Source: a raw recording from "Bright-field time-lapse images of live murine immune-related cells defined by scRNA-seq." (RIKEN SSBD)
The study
The depositors filmed single live mouse cells without labels, then isolated each with an automated cell picker and profiled it by single-cell RNA sequencing, which assigned its type. One set covers three cell lines (T cell, leukemia, hematopoietic progenitor); the other covers primary blood CD4+ T, CD8+ T and B cells.

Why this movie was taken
It is one recording of many in a collection pairing bright-field movies with sequencing-defined cell types, and was not chosen for any event. It shows one cell assigned to the leukemia line; the file name suggests the three lines were imaged as a mixture. Greyscale transmitted light, Nikon Ti2-E inverted microscope, 20x objective, one focal plane. Brightness is optical contrast and depends on focus; there is no reporter. 30 frames, 1 min apart, 0 to 29 min. The field is a 32 x 32 µm crop, enlarged 4x (bicubic) from 100 x 100 to 400 x 400 pixels (0.08 µm per pixel as shown), with one fixed contrast; fine detail is limited. The crop appears re-centred on the cell in each frame (inferred), so travel cannot be read. No treatment, stimulus or control is recorded; medium, temperature and substrate are unknown.

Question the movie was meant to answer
What do the outline, size and internal texture of this live, unlabelled cell look like over 29 min, and do they change?

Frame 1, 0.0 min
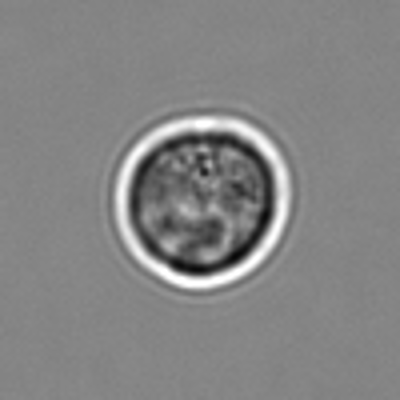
This is a single mouse leukemia-line cell, a blood-lineage blast that grows and divides without the normal limits. The cortex, a thin actomyosin layer under the plasma membrane, can hold a weakly attached cell round through tension, and local weakening or actin growth lets blebs or ruffles form. Roundness is not a fixed trait of this line: other cells of the same assigned line in this collection are polarised and push out lobes and thin processes. In other leukemic lines a large nucleus fills most of the cell, leaving a narrow cytoplasm with mitochondria, vesicles and some lipid droplets. With no stimulus or label, the movie asks how steady the outline, size and contents of an undisturbed cell are over half an hour, and it can report only shape and refractive texture.

At the start the cell is rounded and apparently intact, about 11 to 13 µm across depending on where the edge is placed within its refractive rim. A continuous, sharp margin argues against gross membrane rupture, and only slight flattenings and a shallow notch on one side break the circle; no bleb or protrusion shows. Small, high-contrast granules cluster near one pole, probably vesicles or lipid droplets. Broader dark patches bounded by a paler curve lie toward the opposite side, possibly part of the nucleus or its nucleoli, though one focal plane cannot settle that. Nothing here identifies a cell-cycle stage.

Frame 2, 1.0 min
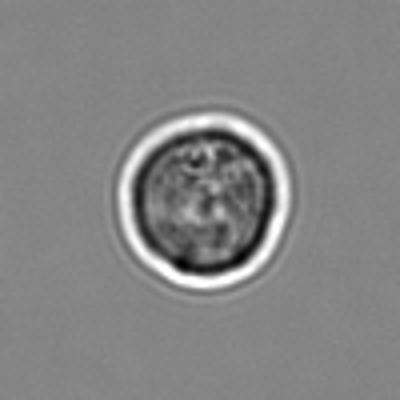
The cell keeps its size and intact margin while its contents rearrange within a minute, so the interior is mobile under a fairly stable cortex. The granules stay near the same pole but have regrouped: the compact pair of dark spots has given way to a cup-shaped cluster, with a separate dark patch beside it closer to the margin. In Jurkat T cells, small organelles jostle through ATP- and myosin II-dependent forces (PMC8222795); such jostling or motor transport could be at work here.

The broad dark patches opposite have lost contrast and their pale border is fainter. A small roll of the cell or a slight focus change could do this without any change in the nucleus. The shallow notch persists in the same place and looks a little sharper, and the interior texture shows no net turn, which argues against a large rotation in the image plane. A flattening on one flank, faint at the start, has deepened to about 0.3 µm and now lies some 20° nearer the granule pole. It makes the outline more angular, perhaps from uneven cortical tension, but two frames cannot show whether one dent moved or a second formed.

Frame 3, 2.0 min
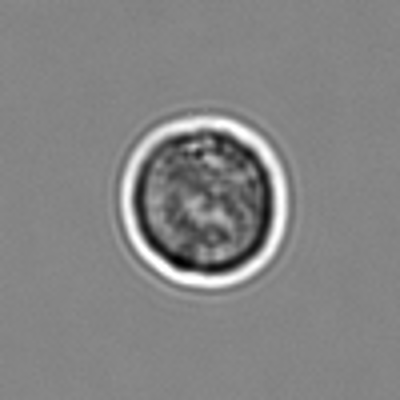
The cell keeps reshuffling its contents beneath a cortex that still holds it round, with no bleb and no size change beyond the uncertainty of the edge. At the granule pole, the cup-shaped cluster has broken up into a small dark spot flanked by bright patches, now closer to the margin, and several fine dark granules lie along the neighbouring flank. Motor transport or active jostling could move vesicles this way, but so could a slight roll that brings other granules into the focal plane.

The dark inner rim is thinner and uneven beside the cluster, perhaps because granules press up against the cortex or because their contrast overlaps the edge. The shallow notch opposite persists for a third frame, so it is probably a real local feature of the surface. The flank flattening has not gone but has shifted a further 25° or so toward the granule pole, with a low outward swell following behind it. A local cortical contraction travelling round the cell could do this; an in-plane roll is unlikely, because the notch and the interior texture did not move with it. A dark patch with a pale centre now shows near the notch side, but it cannot be assigned to the nucleus.

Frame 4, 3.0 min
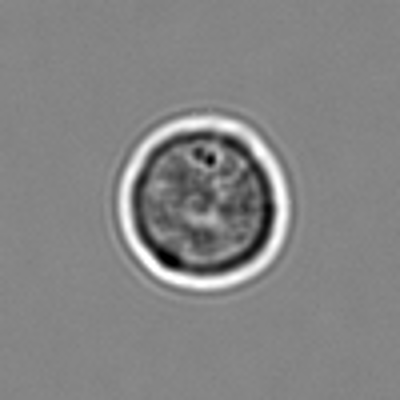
The cell stays round, intact and unchanged in size within the edge uncertainty, while its granules again form a tight dark pair near the same pole. This resembles the pair at the start, so the "broken up" cluster of the last note was more likely the same granules seen at another depth or tilt than a real dispersal. The pair could be two lipid droplets or vesicles held near each other, although their identity across frames is not certain. The inner rim beside them is even again, which weakens the idea that granules were pressing on the cortex.

The notch has softened, and its thick dark edge has shifted some 10° round the margin; the interior texture has turned about 10° to 15° the same way, so a small roll of the whole cell probably contributes. The flank flattening moves the opposite way, about 20° further toward the granule pole, still roughly 0.2 µm deep. Over three minutes it has probably crept some 70° round the cell at about 2 µm per minute, against the turn of the contents. That suggests a travelling change in cortical tension, although one frame a minute cannot exclude separate dents. Cortical contraction waves travel round other cells, such as mouse blastomeres (PMC8982894). The pale-centred patch near the notch is no longer distinct, so it gives no evidence of a nuclear structure.

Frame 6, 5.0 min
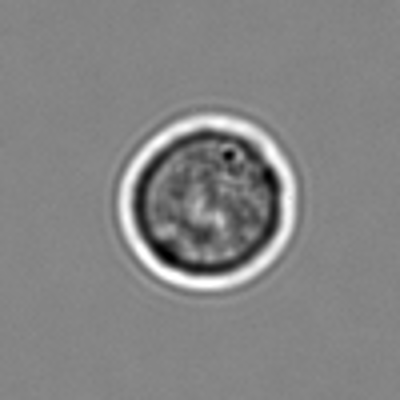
The cell's cortex stays slightly uneven while its granules and interior texture swing together, so a small roll of the whole cell probably contributes. The flattening on the flank beside the granule pole has become shallower, about 0.1 µm, with a thick dark edge and a faint swell of 0.1 to 0.2 µm just beyond it. A new flattening of about 0.2 µm lies on the other flank of the pole. Local differences in cortical tension could produce both, but they are near the limit of the edge, and there is no distinct bleb.

The granules have moved about 1 to 1.5 µm toward the dark-edged flank, mostly in the first minute, when they also blurred into the rim. One now shows as a sharp dark spot with a paler companion deeper in, so the two probably sit at different depths. The opposite notch softened and then sharpened again, shifting only a few degrees in the same rotational sense. The texture turned about 10° and the main granule about 15°, so in-plane rolling explains much of the swing. The granule also ended about 0.6 µm nearer the margin, so tilt or transport within the cytoplasm is also likely.

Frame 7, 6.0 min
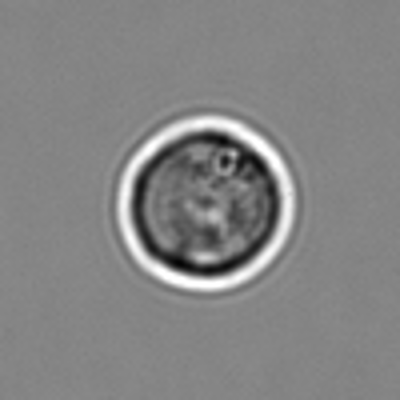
The cell's cortex smooths the small ripple on the flank beside the granules into a gently flattened stretch, with size unchanged and no bleb. The outline as a whole is no rounder than at 5 min, because a flattening of about 0.2 µm persists on the other flank of the granule pole. The ripple was probably a brief fluctuation in cortical tension, or a feature that rolled out of view.

The thick dark edge at the opposite notch has moved roughly 10° to 15° round the margin, and a dark edge on the granule flank and the interior texture have shifted by a similar amount in the same sense, so the cell probably rolled slightly back. The sharp granule has not followed; it lies about 0.4 µm deeper, now ringed by a pale border, with a dark patch between it and the cortex. A tilt could change both depth and contrast, but the granule could also be moving separately in the cytoplasm. The rearranged central texture still does not define the nucleus.

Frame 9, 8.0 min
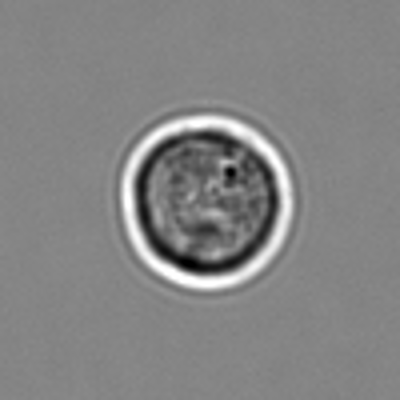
The cell keeps moving its contents beneath a round, bleb-free cortex, and the granule pair now sits deeper. At 7 min two sharp dark spots lay side by side about 1.2 µm apart. The dark patch by the cortex in the last note was therefore probably the second granule, out of focus. By 8 min one spot is sharp and very dark, about 0.7 µm nearer the cell centre than the sharp granule at 6 min, with a fainter one beneath it. Which granule is which is uncertain.

The thick edge at the notch moved only about 5° over the interval, so in-plane rotation explains little of this. Motor transport, jostling or a tilt of the cell remain possible. A dark patch under a pale arc on the notch side has held its place since 6 min and broadened. That persistence suggests a real structure, perhaps a nuclear boundary or nucleolus. The granule-side margin is slightly rippled and the cell slightly narrower, both within edge uncertainty.

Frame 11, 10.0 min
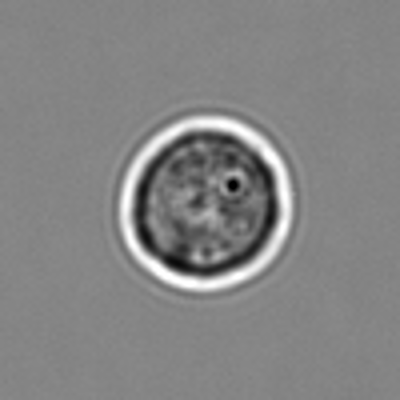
The cell probably turns slightly in the image plane while its cortex keeps it intact and the same size. In the first minute the dark granule moves about 1 µm inward while the thick edge at the notch barely shifts, so transport, jostling or a tilt fits that step better. In the second minute the granule and the edge swing round the cell in the same sense by roughly 10°, a small granule near the opposite margin swings about 15°, and the interior texture turns by about as much. A small whole-cell roll would carry all of them, and the main granule comes partly back out.

The granule is now one sharp dark spot with a clean pale ring, as expected of a compact, strongly refracting body such as a lipid droplet or dense vesicle. Its companion is no longer visible; it may be at another depth, and fusion cannot be shown. The dark patch beneath the pale arc breaks up, and small dark granules appear near that margin, weakening the earlier nuclear reading. The outline becomes more angular, with flat stretches up to about 0.2 µm deep, perhaps from uneven cortical tension, but no bleb.

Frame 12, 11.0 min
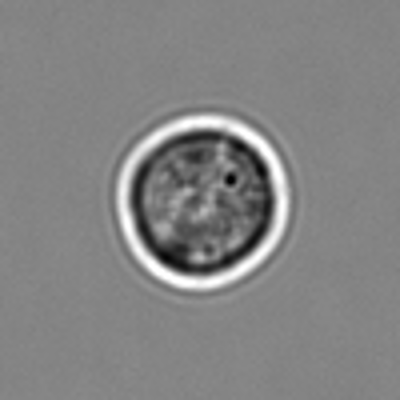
The cell's cortex relaxes only partly toward a rounder outline while its most obvious granule holds almost still. The angular flanks and the notch have softened, but a shallow flat stretch of about 0.2 µm shows elsewhere on the margin, with no change in size and no bleb. The angular shape of the last note therefore looks like part of a continuing small fluctuation, perhaps in cortical tension, although a tilt could hide or reveal the same features.

Relative to the cell centre, the granule, the notch's thick edge and the interior texture each shift by only a few degrees, so the suggested in-plane roll has not clearly continued. The granule stays compact and dark, but its pale ring is weaker, probably from a small change in its depth or in focus. Finer texture still rearranges around it: a pale streak now reaches the cortex near the granule, and a pale patch appears beside the notch. Cytoplasmic stirring or slight tilt could produce both, and neither outlines the nucleus.

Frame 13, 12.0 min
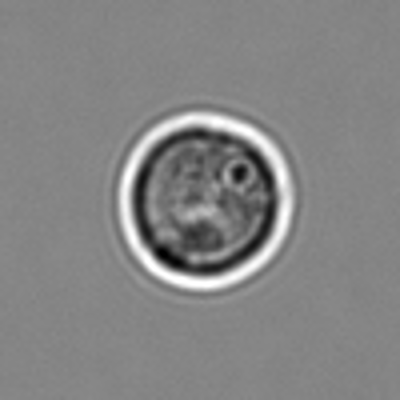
The cell keeps its round cortex and its size while its main granule moves about 0.7 µm straight outward, continuing the outward drift that followed its deepest position at 9 min. The granule keeps its angular position, and the notch's thick edge, now darker and sharper, shifts only about 5°, so in-plane rolling cannot explain the step. Short motor-driven runs, jostling or a tilt of the cell could. The granule also looks larger and slightly elongated inside a wider pale ring. A change in its depth or in focus probably spreads its contrast, or its lost companion may overlap it; real growth or fusion in one minute is not shown.

On the notch side, a broad dark patch about 3 µm wide stands out again below a pale band, and the small granules near that margin are gone. The patch's return suggests that its earlier break-up was partly a focus or tilt effect, so a nuclear structure remains possible but unproven. A tiny irregularity in the margin near the granule pole is within flicker.

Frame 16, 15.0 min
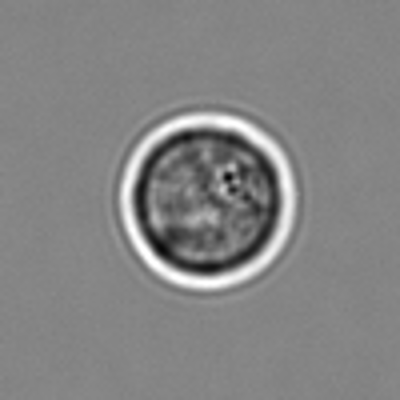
The cell again brings a second granule into view beside the first while its cortex holds it round and unchanged in size. The main granule moves inward by about 1.1 µm from 12 to 14 min, first swinging some 10° round the cell and then returning; by 15 min it swings a further 10° to 15° back at nearly constant depth. Two compact dark spots now lie about 1.1 µm apart, close to their 7 min spacing, so the lost companion was probably at another depth or overlapped, and fusion now looks unlikely. Fainter spots continue in a row toward the cortex; vesicles sharing a microtubule track could do this, but chance alignment is possible.

The notch's thick edge fades at 13 min, and a weaker dark edge then returns near its old place. In the last minute this edge moves about 10° in the same sense as the granule, and the texture about 5°, so a small roll may contribute to that swing. It cannot explain the inward run, which leaves tilt or separate transport. The broad dark patch shifts and becomes mottled, so it still does not define the nucleus. The granule-side margin, flattened since 13 min, now has a shallow dent, perhaps from uneven cortical tension; there is no bleb.

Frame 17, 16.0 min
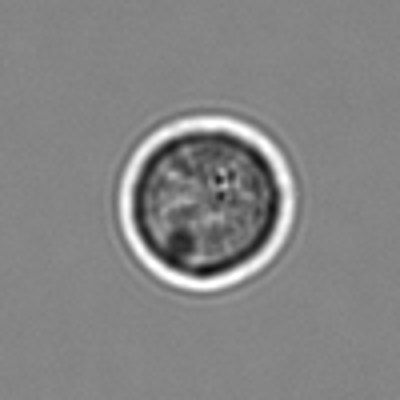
The cell's cortex becomes uneven in a new place: the shallow dent beside the granules relaxes, while the margin next to the notch side draws into a blunt corner with a flatter stretch beyond it. Size is unchanged and no bleb projects from the outline, so this is probably another brief shift in cortical tension or a tilt.

Inside that region, the mottled patch gives way to a distinct, evenly dark round body about 2 µm across. It could be a large vacuole, a nucleolus, or a small bleb or dimple seen face-on; transmitted light cannot separate these, and its contrast depends on focus.

The main granule swings another 10° to 15° round the cell and moves about 0.4 µm inward. The rim pattern and, less clearly, the interior texture shift by a similar angle, so a small whole-cell roll probably carries part of this. The likely companion moves inward further, about 1 µm, without turning, so rigid in-plane rotation is not enough; tilt or separate transport must contribute. A third spot now lies beside them and the row toward the cortex is gone, which weakens the shared-microtubule reading.

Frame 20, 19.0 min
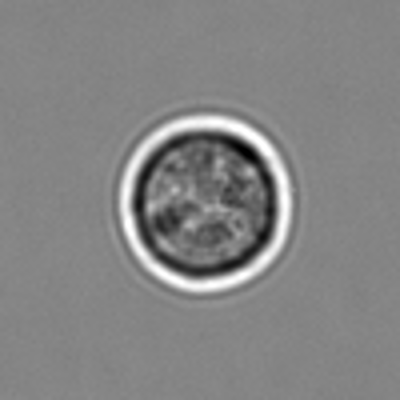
The cell brings its cortex back close to a smooth circle while its two granules separate and then drop out of focus, so the contents keep moving at constant cell size. The blunt corner mostly relaxes by 18 min. A flattened stretch appears on the granule-side flank at 17 to 18 min and smooths by 19 min, leaving a thick dark edge; no bleb shows.

The main granule, if correctly followed, moves about 1.1 µm in the first minute, mostly round the cell, and then about 0.7 µm outward by 18 min, blurred. Its companion stays put until 18 min. Unequal movement favours transport or jostling, though tilt could contribute. By 19 min neither is sharp; a change of depth could hide both, so loss is not shown.

The round dark body loses its crisp outline within a minute, making the large-vacuole or nucleolus readings less likely than a transient surface or depth effect. A mottled patch there then swings about 30° round the cell by 19 min, if it is one structure. The thick edge opposite does not follow, which argues against a rigid in-plane roll.

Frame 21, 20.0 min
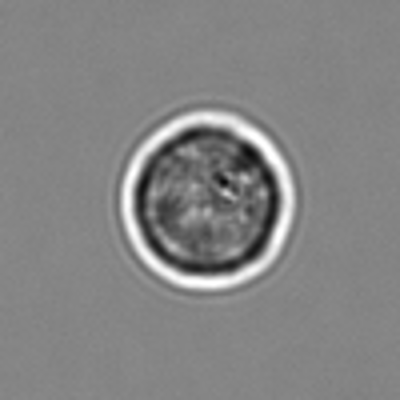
The cell brings a sharp, very dark granule back into focus within a minute, supporting the earlier view that its granules had changed depth and not been lost. The body lies about 2 µm from the cell centre, close to where a blurred dark patch lay at 19 min, so it may be one of the original pair, though its identity is uncertain. A bright streak about 1 µm long borders it, perhaps a neighbouring vesicle or droplet at another depth, or simply the granule's own refraction.

The mottled patch and pale arc across the cell fade together, as a slight tilt or focus change would produce. The thick cortical edge stays within a few degrees of its position, so in-plane rolling is small, but its darkness now spreads inward, perhaps from material lying against the cortex. The outline turns faintly angular, with a shallow dent beside that edge. Cell size is unchanged and no bleb shows, so the dent is within the usual cortical fluctuation.

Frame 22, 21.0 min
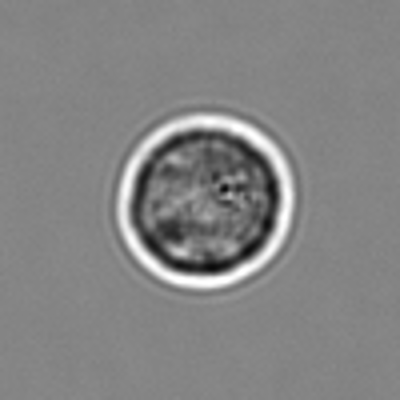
The cell keeps stirring its contents beneath a round cortex of unchanged size. Its sharp granule swings roughly 15° round the cell, staying about 1.8 µm from the centre, while the dark patch across the cell, now darker and more compact, shifts some 25° in the opposite sense if it is the same structure. If so, the opposite movements argue against a rigid in-plane roll as the whole explanation, leaving tilt or separate movement in the cytoplasm.

The bright streak beside the granule breaks into small pale patches, and several fainter dark spots now lie about 1 to 1.2 µm around it. This could be a loose cluster of vesicles or droplets at different depths, although overlapping refraction could add false spots.

The shallow dent smooths out and the thick cortical edge beside it fades along with its inward shadow. Any material there has moved away or left focus, so lasting attachment to the cortex looks unlikely. No bleb forms.

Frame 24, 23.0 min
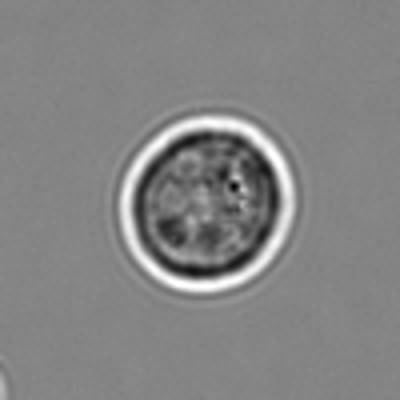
The cell keeps moving its granules under a closed cortex of constant size, and it briefly brings at least four compact bodies into view together at 22 min. This supports a loose cluster of vesicles or droplets; overlapping refraction alone is now a less likely source of the extra spots. If the darkest is the same granule, it moves about 0.9 µm outward and swings some 15° round the cell in the first minute, then swings back at nearly constant depth. The others fade by 23 min, probably by leaving focus.

The dark patch across the cell stays within a few degrees throughout, so the granule's back-and-forth step is local transport, jostling or tilt, not in-plane roll. The patch darkens and a second appears beside it, with pale rounded outlines nearby; nucleoli, chromatin or vacuoles are all possible.

The cortex is at its smoothest at 22 min, then within a minute flattens on two opposite flanks by about 0.25 µm each, making the cell an oval about 7% longer than wide, without blebs. Since the measured area hardly changes, a redistribution of cortical tension or a tilt is more likely than swelling. Another refractive object, possibly a neighbouring cell, enters the crop about 15 µm away, without contact.

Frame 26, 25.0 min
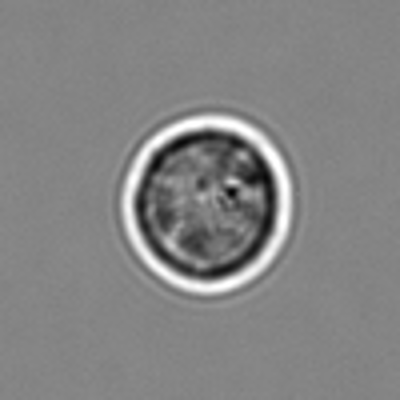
The cell keeps an oval shape whose long axis turns, without changing size or forming blebs. The elongation of 23 min eases to about 4% at 24 min on nearly the same axis, then strengthens to about 6% at 25 min with the axis some 25° further round. The flattened flanks shift the same way, so one deformation is probably moving round the cortex. The interior texture shows no clear matching turn, so a redistribution of cortical tension fits better than an in-plane roll, although a tilt could present a different profile.

The main granule moves about 0.7 µm inward in the first minute, elongated and softer, then returns to a sharp spot about 0.2 µm further out. The softer, longer shape may be defocus or overlap with a neighbour, since fine spots lie beside it by 25 min. Dark material also thickens the cortex on that flank at 24 min and reaches inward by 25 min.

The dark patch across the cell holds still until 24 min. Then it and its neighbour, if correctly matched, swing about 20° to 25° together while the granule shifts slightly the opposite way. Their shared motion suggests one body turning, possibly the nucleus, but tilt remains possible. The object at the crop edge has gone from view, without contact.

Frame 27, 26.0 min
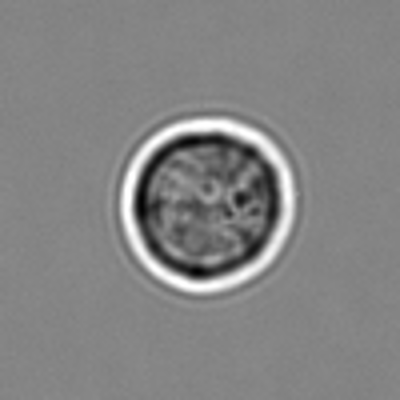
The cell probably makes a small roll while its cortex relaxes from the slight oval to a rounder, more angular outline of unchanged size. The main granule, a faint spot near the cell centre, the rim pattern and the interior texture all swing the same way by roughly 15° to 18°, and dark material under the granule-side cortex by somewhat less. Such agreement was missing in the last minute. Pure in-plane rotation still fails, because the granule also moves about 0.5 µm outward while the central spot moves inward; tilt or separate transport probably contributes.

Two smaller dark spots now stand about 1.5 µm from the granule, again fitting a loose cluster of vesicles or droplets. The central spot gains a pale ring, as a compact refracting body could when its depth or focus changes. The paired patches across the cell fade and break up, weakening the suggestion of a turning nucleus.

A shallow dent on the granule flank and a blunt, dark-edged corner elsewhere could reflect uneven cortical tension. Neither is a bleb.

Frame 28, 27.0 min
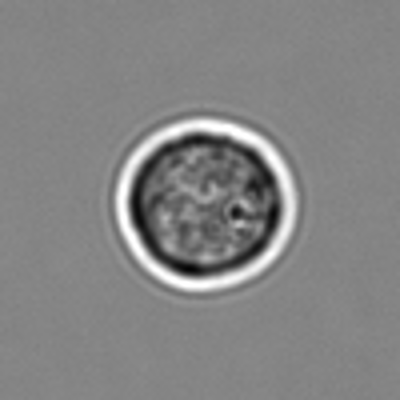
The cell moves its main granule a relatively long way while its cortex stays closed but becomes oval again. If it is the same body, the granule travels about 1 µm, swinging some 25° round the cell at nearly constant depth. The dark-edged corner of the cortex follows by only 5° to 10°, the interior texture hardly turns, and a dark patch beneath the granule-side cortex darkens almost in place, so the small roll suggested in the last note explains little here. Motor transport, jostling or tilt must do most of it. Alternatively, one of the smaller spots, which lay nearer this position, has come into focus as the first granule left.

A dark strand now joins the granule to the cortex where another small spot lay; aligned vesicles or a filament track could do this, but overlapping refraction is as likely. The central spot's pale ring opens into a hook, as a depth change might cause.

The cell is now about 6% longer than wide, much as at 25 min, but along an axis nearly at right angles to that one, with opposite flanks flattened by about 0.25 µm. Its area is unchanged, so cortical tension has probably shifted round the cell, or a tilt presents another profile. Faint ripples appear on another stretch of margin, without a bleb.

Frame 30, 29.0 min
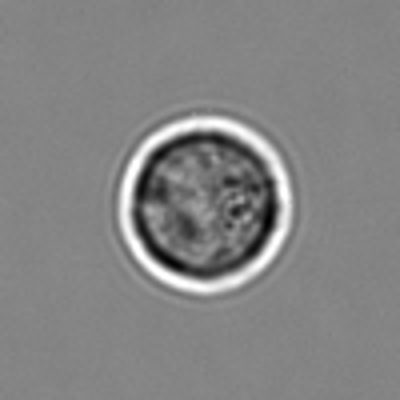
The cell ends the half hour round and intact at about its starting size, still moving its contents under a fluctuating cortex. Its main granule now hardly moves, staying about 2.5 to 2.7 µm from the centre and drifting only a few degrees, in contrast to the roughly 1 µm step of the last note. Such pauses fit intermittent motor transport or jostling, though tilt could also produce the earlier step.

The dark strand to the cortex is gone at 28 min, which weakens the track reading. A small spot then lies about 1.3 µm from the granule and remains near it at 29 min, when several others sharpen nearby, again supporting a loose cluster of vesicles or droplets at different depths. Two broad dark patches stand out across the cell, but still do not define a nucleus.

The oval of 27 min eases to about 4% at 28 min and is almost gone at 29 min, when the outline is among the smoothest of the movie. The movie shows no lasting change in shape or size, and no distinct bleb or division.

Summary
The cell is a rounded mouse leukemia-line blast. Cortical actomyosin tension probably keeps it round while motor transport and active jostling move its contents; neither force was measured here. In Jurkat T cells, small-organelle jostling depends on ATP and myosin II (PMC8222795). From 0 to 29 min the cell kept a closed margin and a width of about 11.7 µm at mid-rim. Shallow flattenings of 0.2 to 0.3 µm (0 to 3, 10, 16 to 17 min) and ovals 6 to 7% longer than wide (23, 25, 27 min) relaxed or moved round within minutes, so the cortex fluctuates. No distinct bleb or division appeared.

The granules, probably vesicles or lipid droplets, moved throughout. Two sharp spots at 7 and 15 min, and at least four at 22 min, suggest a loose cluster at different depths. Their steps of up to about 1 to 1.5 µm alternated with pauses. Some steps were shared with the interior texture and rim (9 to 10, 25 to 26 min), as a small roll would give; others were not, so local transport or jostling probably contributes, though tilt cannot be excluded. The dark patches opposite never defined a nucleus.

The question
The movie answers the question partly. It is clear about outline and size: the cell is nearly circular, with only small, reversible departures, and its mean diameter changes by about 1%, which focus alone could produce. Internal texture does change. Compact granules shift and pass in and out of focus (6, 15, 19 to 22, 29 min), and broad dark patches fade and return. Whether the organelles themselves rearranged is less clear, because tilt or focus can alter the texture in one optical plane. Volume, nucleus and cell-cycle stage cannot be read. Three other cells of this assigned line in the collection are polarised and push out lobes and thin processes, so a quiet round outline is not typical of the line. Weak attachment, a resting state or rounding for mitosis (PMC7423972) could each explain it; the movie does not separate them.

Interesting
1. At 0 to 3 min a flattening seems to creep about 70° round the margin, at roughly 2 µm per minute, against the slight turn of the contents. From 23 to 25 min and again from 25 to 27 min the oval's axis turns, by more than the contents do. Contraction waves travel round mouse blastomeres, with periods of 80 to 150 s (PMC8982894), and something similar may run here. Confidence is low to moderate, because one frame a minute can link separate dents. Imaging every few seconds with an actin or myosin label and ROCK inhibition would test it.

2. The granule cluster ends about 100° round the cell from its start, advancing through 6, 15, 21 and 29 min. The interior texture turns the same way by about 60° when frame-to-frame shifts are added. The interior may turn slowly, or the whole cell may roll. Confidence is moderate for the drift and low for its cause. Surface beads, a live nuclear dye and 3D imaging would separate these.

3. The granules usually occupy one side, facing the broad patches. In migrating T cells, endo-lysosomes gather at the uropod, the rear of the cell (PMC13503823), and in one protruding cell of this line dark granules sit at the end away from the protrusion. This round cell may keep a similar polarity. Confidence is low to moderate. Centrosome, lysosome and lipid-droplet labels, with microtubule depolymerisation, would test it.

4. A round dark body about 2 µm across was distinct at 16 min but had lost its outline by 17 min. It may be a surface dimple or a small bleb seen face-on. Confidence is low. Fast focal stacks with membrane and fluid-uptake dyes would test this.

